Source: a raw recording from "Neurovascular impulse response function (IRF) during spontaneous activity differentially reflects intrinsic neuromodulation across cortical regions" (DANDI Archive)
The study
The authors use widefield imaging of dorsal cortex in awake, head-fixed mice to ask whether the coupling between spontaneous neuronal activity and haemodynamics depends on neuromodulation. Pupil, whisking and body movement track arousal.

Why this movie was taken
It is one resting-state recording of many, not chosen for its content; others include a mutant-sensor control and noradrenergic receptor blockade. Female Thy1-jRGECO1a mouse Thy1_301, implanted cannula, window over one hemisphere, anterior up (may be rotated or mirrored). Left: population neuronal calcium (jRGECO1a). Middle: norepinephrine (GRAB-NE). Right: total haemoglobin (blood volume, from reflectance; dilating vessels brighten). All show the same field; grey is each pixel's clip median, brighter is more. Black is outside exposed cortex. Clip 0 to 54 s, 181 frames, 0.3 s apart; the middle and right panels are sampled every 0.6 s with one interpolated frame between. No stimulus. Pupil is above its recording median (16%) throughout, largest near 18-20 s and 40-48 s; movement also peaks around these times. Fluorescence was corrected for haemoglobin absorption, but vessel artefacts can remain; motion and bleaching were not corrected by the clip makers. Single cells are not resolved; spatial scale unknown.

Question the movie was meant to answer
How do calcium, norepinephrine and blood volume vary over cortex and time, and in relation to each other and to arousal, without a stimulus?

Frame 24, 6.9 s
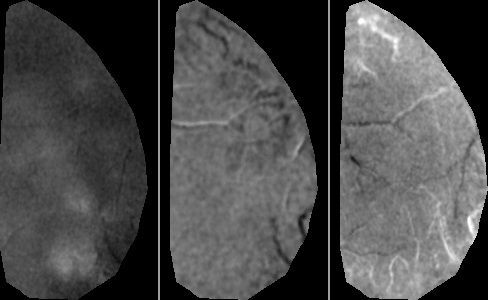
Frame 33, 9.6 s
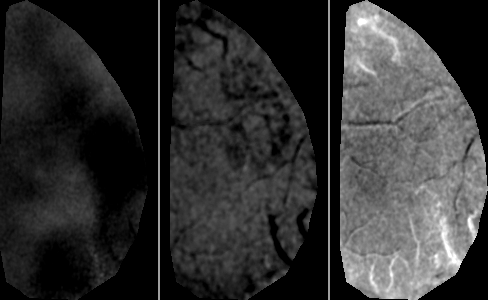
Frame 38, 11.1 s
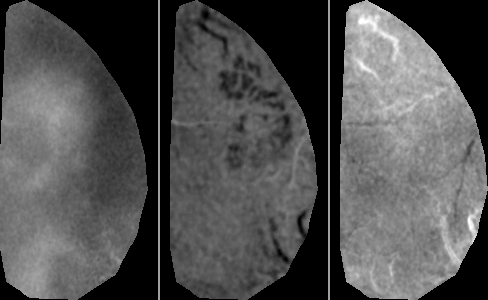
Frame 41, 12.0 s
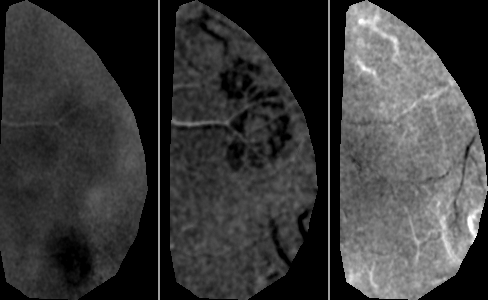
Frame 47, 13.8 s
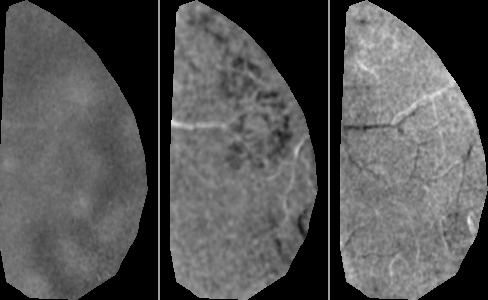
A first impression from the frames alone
Visual cortex repeatedly drops out as one discrete territory. Seen: a rounded, often sharply bordered calcium trough returns to nearly the same posterior place at 3.0, 6.0, 9.6, 10.8, 12.0-12.3, 22.5, 24.6, 29.4, 32.4, 35.4, 47.7 and 54.0 s, sometimes with a narrow active strip on its medial side (9.0, 10.8 s). The same area also has bright foci (4.5, 6.9, 18.6, 39.3 s). The troughs occur mainly outside the largest bouts. Established: mouse visual cortex can show slow rhythmic 3-5 Hz membrane oscillations in quiet wakefulness; 0.3 s sampling could alias such a rhythm. Inference: these may be area-wide suppressed phases of a visual thalamocortical rhythm, or responses to blinks, eye movements or changing pupil-gated light from the imaging lamps.

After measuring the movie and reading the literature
Visual cortex flickers as one patch at rest
In two resting mice a rounded patch at the back of the cortex, probably the main visual area, briefly goes darker than its surroundings, but it brightens about as often, so it looks like ordinary area-by-area activity; whether a fast hidden rhythm lies behind it cannot be told from this movie.

What cannot be tested comes first. The movie keeps calcium every 0.3 s, so a 3-5 Hz visual rhythm is beyond direct view. A spectral test found no peak in 3 of 4 recordings, but a control showed that it mostly misses injected rhythms of short coherence in those three. Blinks and saccades are also untestable, because pupil comes as 2 s means. The cause is therefore open.

The dark posterior patch is real. Its calcium is below the surround at 13 of 13 listed times, by 1.3% dF/F or more at 10, and among the lowest 6% of frames at 6. It recurs in one place. Two listed times are unremarkable, and at 3.0 and 9.6 s most of the fall is shared with other cortex. In raw units deep quiet troughs occurred here and at none of six comparison sites.

It does not behave like a switch. The patch fluctuates strongly, both ways: skew is slightly positive in 4 of 4 recordings from two mice, mid-range among cortical sites, while a dozen injected drop-outs make it clearly negative. Minima do outnumber maxima slightly in 3 of 4, and display clipping trims the darkest values in two, so a small excess of troughs is not excluded. The earlier variance-scaled ranking (percentile 0.38-0.61) agrees but had little power.

It is probably neural. Local calcium leads local blood volume by 0.9 s in 3 of 4 recordings (r 0.36-0.47, p 0.007); under noradrenergic blockade it does not (p 0.22). This lead also appears at other sites.

Could processing make it? Median subtraction decides what is called dark: a variable area resting below its bout-raised median will look like dropping out. Clipping sharpens nothing but truncates depth; smoothing of 0.8-1.5 px is far smaller than the patch; every third frame was kept without averaging, so single-frame troughs may be undersampled. The excerpt was one 54 s clip of each recording. Troughs favour quiet frames in 3 of 4 recordings, not under blockade.

One hoped-for novelty, that troughs fill the area more than peaks do, failed: random cortical sites often show it.

The source paper was not found; its record is silent. PMC6510533 already shows area-structured ongoing fluctuations including visual cortex. I judge this a new instance of a known kind, low interest. The 10 Hz data, retinotopy and eye video would decide the rest.

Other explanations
1) Suppressed phases of a 3-5 Hz visual rhythm, about 12%: CANNOT BE TESTED HERE. The spectrum shows no peak in 3 of 4 recordings (p 0.17, 0.61, 0.68) but p 0.02 under blockade, uncorrected. The test nearly always finds an injected perfectly coherent 4 Hz rhythm of 1 SD (25, 19, 25, 25 of 25) but in the three unblocked recordings mostly misses one of 5 s coherence (1, 4, 4 of 25) or 1 s (0, 2, 0 of 25), so absence of a peak means little. Needs the 10 Hz data or LFP.
2) Eye causes (lamps, blinks, saccades, pupil-gated light), about 8%: the laboratory's published rig has a hemisphere that shields the eyes (PMC11177117), but that this rig was used is inference. Pupil is given only as 2 s means; contrast v pupil rho 0.52 in the main movie, 0.10 in 16137792. No eye video, so untested.
3) Haemoglobin-correction, motion or vessel artefact, about 5%: delay of calcium before haemoglobin in 3 of 4 with zero-lag r -0.03, 0.02, 0.10 argues against; under blockade zero-lag r is -0.18 with no significant lead, so it is not excluded there.
4) A distinct all-or-none suppressed state, about 5%: against it, positive skew in 4 of 4; for it, raw-unit troughs confined to this patch in the main movie, minima outnumbering maxima in 3 of 4, and floor clipping.

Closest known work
NEAREST, opened in passages: PMC6510533, widefield voltage and calcium imaging in mice, with seed maps of ongoing fluctuations by area and monocular V1 less bilateral than the rest. Same: spontaneous, area-structured fluctuation including visual cortex. Differs: correlations during a task or passive viewing; no separate treatment of troughs in passages read. Left as new: only that single trough frames outline the patch in these recordings.
PMC5648115 (opened, passages): Thy1-GCaMP6 connectivity awake and anaesthetised, 0.4-4 Hz, visual seeds; calcium and haemoglobin offset about 0.6-1.5 s. Same: area structure and a similar delay size. Differs: correlation maps, not events.
PMC5883328 (opened, passages): arousal depolarises then hyperpolarises V1. Differs: voltage, filters on running and pupil.
PMC10015011 (opened, passages): more local wave patterns awake. Differs: voltage phase patterns.
PMC11136495 (opened, passages): arousal-related cortical activity; nothing on this in passages read.
PMC8018737 (not opened, abstract): 5 Hz V1 oscillations after familiar stimuli; evoked, intracellular.

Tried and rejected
Troughs wider than peaks, dropped as a finding: in quiet frames the area ratio was 1.32, 1.94, 1.97, 1.00 for the patch, but 7, 8, 12 and 7 of 25 random sites show the same at p<0.01 and the patch ranks 0.64, 1.00, 0.80, 0.12 among them. The first version (1695 v 884 px) mixed quiet and bout frames, and that call stopped on a formatting error. Absence of rhythm, withdrawn as evidence: positive control failed for short coherence. Tail rank, demoted: weak positive control. Annulus of 24-36 px with -1.5 threshold found only 6 events, replaced by a 32-50 px surround. Trough-triggered haemoglobin dip reached the shift null's edge only marginally in the main movie (-0.054 v -0.051), clearly in 2, not under blockade. Local NE contrast: no consistent relation in two recordings. Calcium-to-haemoglobin lead is not special to vision: medial, motor and parietal sites show it too, the lateral site does not (p 0.099 twice). Bilateral seeds in 16137879: r 0.59-0.75 across hemispheres, so troughs of one hemisphere alone are not shown.

